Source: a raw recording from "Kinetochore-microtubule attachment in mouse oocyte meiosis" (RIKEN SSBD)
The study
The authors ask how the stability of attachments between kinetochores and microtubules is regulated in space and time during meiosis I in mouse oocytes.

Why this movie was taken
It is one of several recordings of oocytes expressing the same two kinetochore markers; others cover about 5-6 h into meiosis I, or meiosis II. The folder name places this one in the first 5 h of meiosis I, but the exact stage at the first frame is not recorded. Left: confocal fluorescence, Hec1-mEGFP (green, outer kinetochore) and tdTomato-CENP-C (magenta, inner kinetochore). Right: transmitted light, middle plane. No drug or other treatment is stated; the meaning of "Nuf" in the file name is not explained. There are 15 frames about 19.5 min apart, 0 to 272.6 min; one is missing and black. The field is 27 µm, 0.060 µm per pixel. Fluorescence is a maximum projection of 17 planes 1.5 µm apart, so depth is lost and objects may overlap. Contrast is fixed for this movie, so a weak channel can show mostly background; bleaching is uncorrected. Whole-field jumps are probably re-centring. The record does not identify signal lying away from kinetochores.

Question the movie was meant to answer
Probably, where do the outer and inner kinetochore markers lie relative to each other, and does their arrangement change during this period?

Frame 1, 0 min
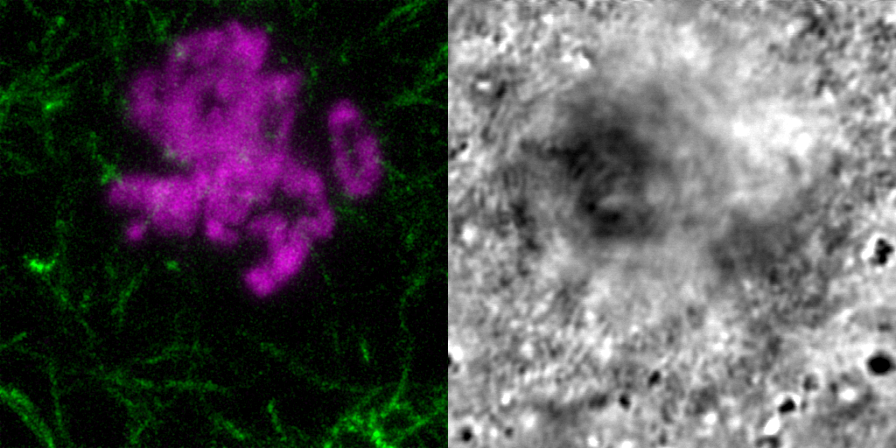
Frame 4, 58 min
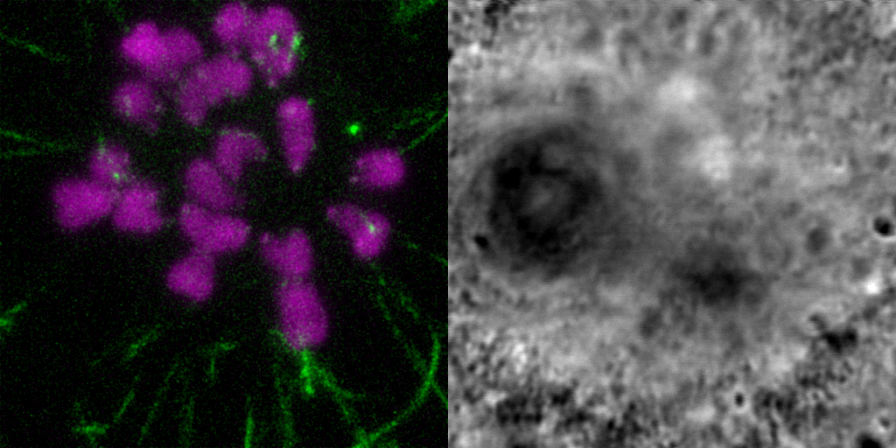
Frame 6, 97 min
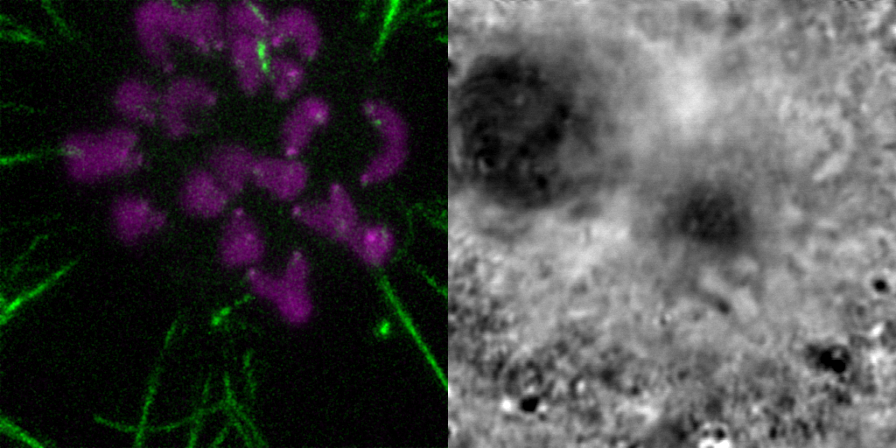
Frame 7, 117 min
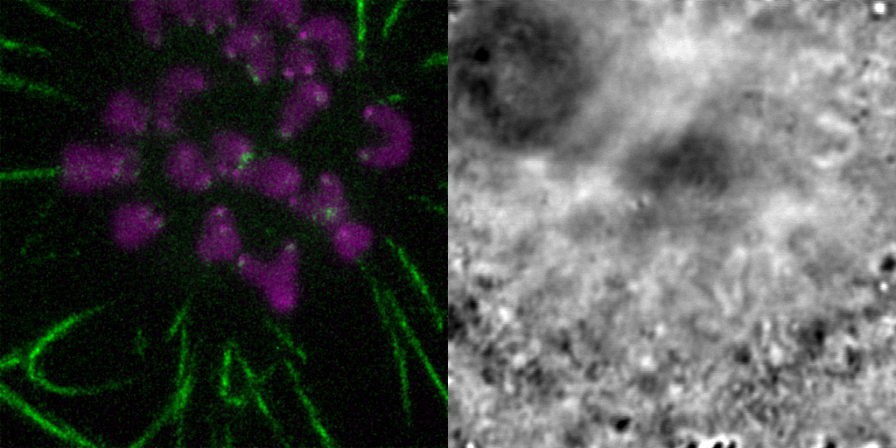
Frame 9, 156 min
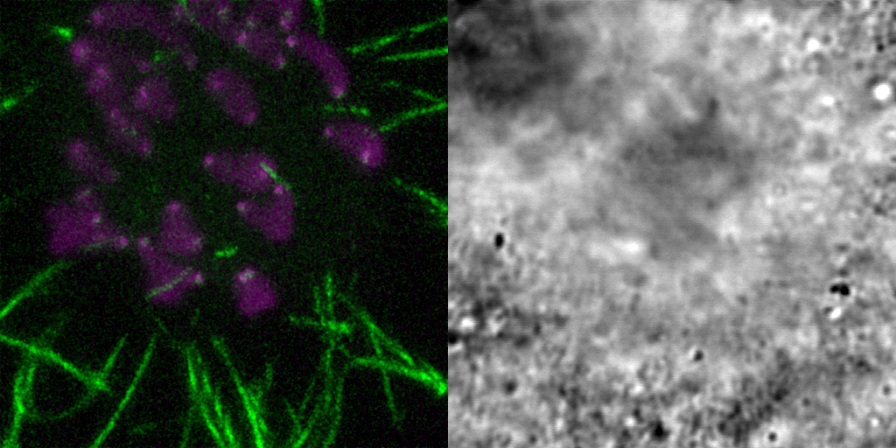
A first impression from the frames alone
Hec1 filaments coarsen from a fine mesh into thick bundles, then into a few long arcs. Seen: at 0 min the Hec1 filaments are many, thin, short and wavy. From 58 to 136 min they are fewer and straighter, at 156-175 min thick, bright and branched or hooked, and by 253-273 min only a few remain, one a smooth arc of well over 10 µm. This looks like progressive bundling and then loss, not simple turnover. Known: Ndc80 complexes bind microtubules and can do so cooperatively. Inference: excess Hec1 may coat and bundle a cytoplasmic microtubule population, or Hec1 may form its own polymers. Smooth bending over many micrometres suggests a stiff bundle or a non-microtubule assembly. The background does not explain this population. Expression level and filaments leaving the imaged volume are the main ordinary explanations.

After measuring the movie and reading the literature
Hec1 threads outside the spindle thin out
In all four maturing mouse eggs filmed from early meiosis with a glowing version of the kinetochore protein Hec1, the protein also lights up a dense web of threads in the cytoplasm, which becomes sparser over four to five hours and nearly disappears in three of them; what the threads are made of was not tested.

What the filaments are made of, and why they go, was not tested: there is no tubulin marker, drug, mutant or full stack. What can be measured is their amount, direction, brightness and width.

These oocytes carry Hec1-mEGFP, a kinetochore protein, yet the brightest green objects lie in the cytoplasm. They are real filaments: a line detector finds none in shuffled background at the same threshold. The first reader described a fine mesh, then thick bundles, then a few arcs. The loss is well supported; the thickening only partly.

At the first frame the cytoplasm holds a dense, randomly oriented web (0.78 µm of filament per µm2). By 58-136 min it is sparser and partly radial (order -0.06 rising to 0.44-0.60). It rebounds around 156 min and falls to 0.09 by 273 min in all measurable parts of the field. Filaments brighten about threefold up to 175 min, when hooked bundles are visible, but median width stays at 0.28-0.36 µm, near the resolution limit, and length does not rise. Projected filament signal doubles and then falls, so this is not simply a fixed pool gathering into bundles. Bleaching does not explain the loss: chromosome-region and kinetochore green rise.

Density declines in 4 of 4 oocytes filmed at 0-5 h and nearly reaches zero in 3; L16 keeps 0.40. Brightness shows no significant rise in any and falls in L15; width rises slightly in L16 and falls in L15. Radial order is clear in 3 of 4 and late in L15. In one 5-6 h movie streaks follow the spindle surface and axis. In one MII movie almost none remain.

The most economical explanation (inference) is that exogenous Hec1, probably with Nuf2, decorates cytoplasmic microtubules that are reorganised as the spindle forms. Cooperative, phosphorylation-sensitive NDC80 binding is established. Against simple coating, the dense spindle is much dimmer than the filaments; local Aurora activity or Hec1/Nuf2 polymers could account for that.

Maximum projection can create false branches and joined lengths, and coarse planes could contribute to the 156-175 min peak. Merging undercounts the early mesh, so projection is unlikely to create the decline; movement out of the sampled volume may add to it.

The record does not mention the filaments. The source paper could not be opened. The nearest paper, PMC12056248, uses Hec1-GFP in mouse oocytes, and its passages read do not describe them; nor do those of five other papers and a review. This is mainly a useful warning about exogenous Hec1-GFP.

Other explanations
1) Hec1/Nuf2 self-polymers not built on microtubules (about 0.25). For: far brighter than the spindle, smooth arcs, a compact bright rod in MII. Against: partly radial order, alignment with the spindle axis at 5-6 h, minute-scale change by eye. 2) Filaments leaving the imaged field or depth (about 0.1 as the whole explanation; probably contributes). For: a 27 µm field and 17 planes 1.5 µm apart sample part of the oocyte, the view is re-centred, and the stack was not available; the first reader's refuting test (a full-volume stack) could not be run, and the 156-175 min peak is the most suspect. Against: loss in all measurable quadrants here, sampled outside area 299-432 µm2 throughout, and decline in 4 of 4 oocytes. 3) Bleaching or fixed contrast (below 0.05 for the loss): chromosome-region and kinetochore green rise in this movie while filaments fall. 4) Progressive bundling of a fixed pool, the first reader's main reading (about 0.1): projected signal is not conserved, median length does not rise, and median width and brightness give no consistent trend across the 4 oocytes. 5) Normal reorganisation of endogenous microtubules merely reported by Hec1 is a version of the best explanation, not excluded. These readings overlap, so the figures need not sum to 1.

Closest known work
Nearest: PMC12056248 (passages opened): Hec1-GFP mRNA in mouse oocytes, MI and MII images; same organism and a similar probe; the passages read mention no cytoplasmic filaments and no time course. Left as new relative to it: the filament population and its decline in 4 oocytes. PMC7253481 (passages opened): same laboratory, Ndc80 and Nuf2 constructs in mouse oocytes, spindle bipolarisation; passages read do not describe Hec1 filaments. PMC12214816 (passages opened): Ndc80-WT/9A/9D and Nuf2 expression in mouse oocytes; passages read report kinetochore levels and spindle shape. PMC7054225 (passages opened): review of cooperative and clustered NDC80 binding to microtubules and its weakening by tail phosphorylation; not oocyte cytoplasm. PMC3030568 (passages opened): EGFP-Hec1 in HeLa gives multipolar spindles and nocodazole-resistant microtubule bundles, mainly at kinetochores; differs in cell type and place. PMC3659288 (passages opened): Hec1 depletion and overexpression in mouse oocytes; no filaments in the passages read. PMC4501430 (passages opened): acentriolar MTOCs and recruitment from the cytoplasm in mouse oocytes; no Hec1 probe. Only passages around search words were read, and figures were not seen.

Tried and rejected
A strict threshold based on the inverted image missed most visible filaments (discarded). Skeleton-based lengths gave side-lobe double lines around bright bundles; replaced by non-maximum suppression. Late-time thickening, brightening and lengthening were tested and are not supported as general trends over 4 oocytes. A first control script returned no output; its lighter replacement finished the main movie and stopped after four frames of the second on time, so quadrants and the shuffled null cover the main movie and those four frames of L15; the arc fit was not reached. An earlier draft said radial order was measured only in the main movie; a check measured it, more coarsely, in all four. In 5-6 h and MII movies the detector picks up low-amplitude signal, so their densities were not compared with the 0-5 h movies. Projection: only a maximum projection is available. Overlap at different depths can create false branches, false crossings and joined lengths, and merged lines undercount the dense early mesh; the last makes the measured loss conservative. Planes 1.5 µm apart can break or dim tilted filaments, so brightness and the 156-175 min peak could partly reflect filament tilt and position. Smoothing and resolution set a floor on width, so modest thickening cannot be excluded; clipping of dark background to zero makes intensities approximate. No filament was followed between frames 19.5 min apart, and turnover was not timed.

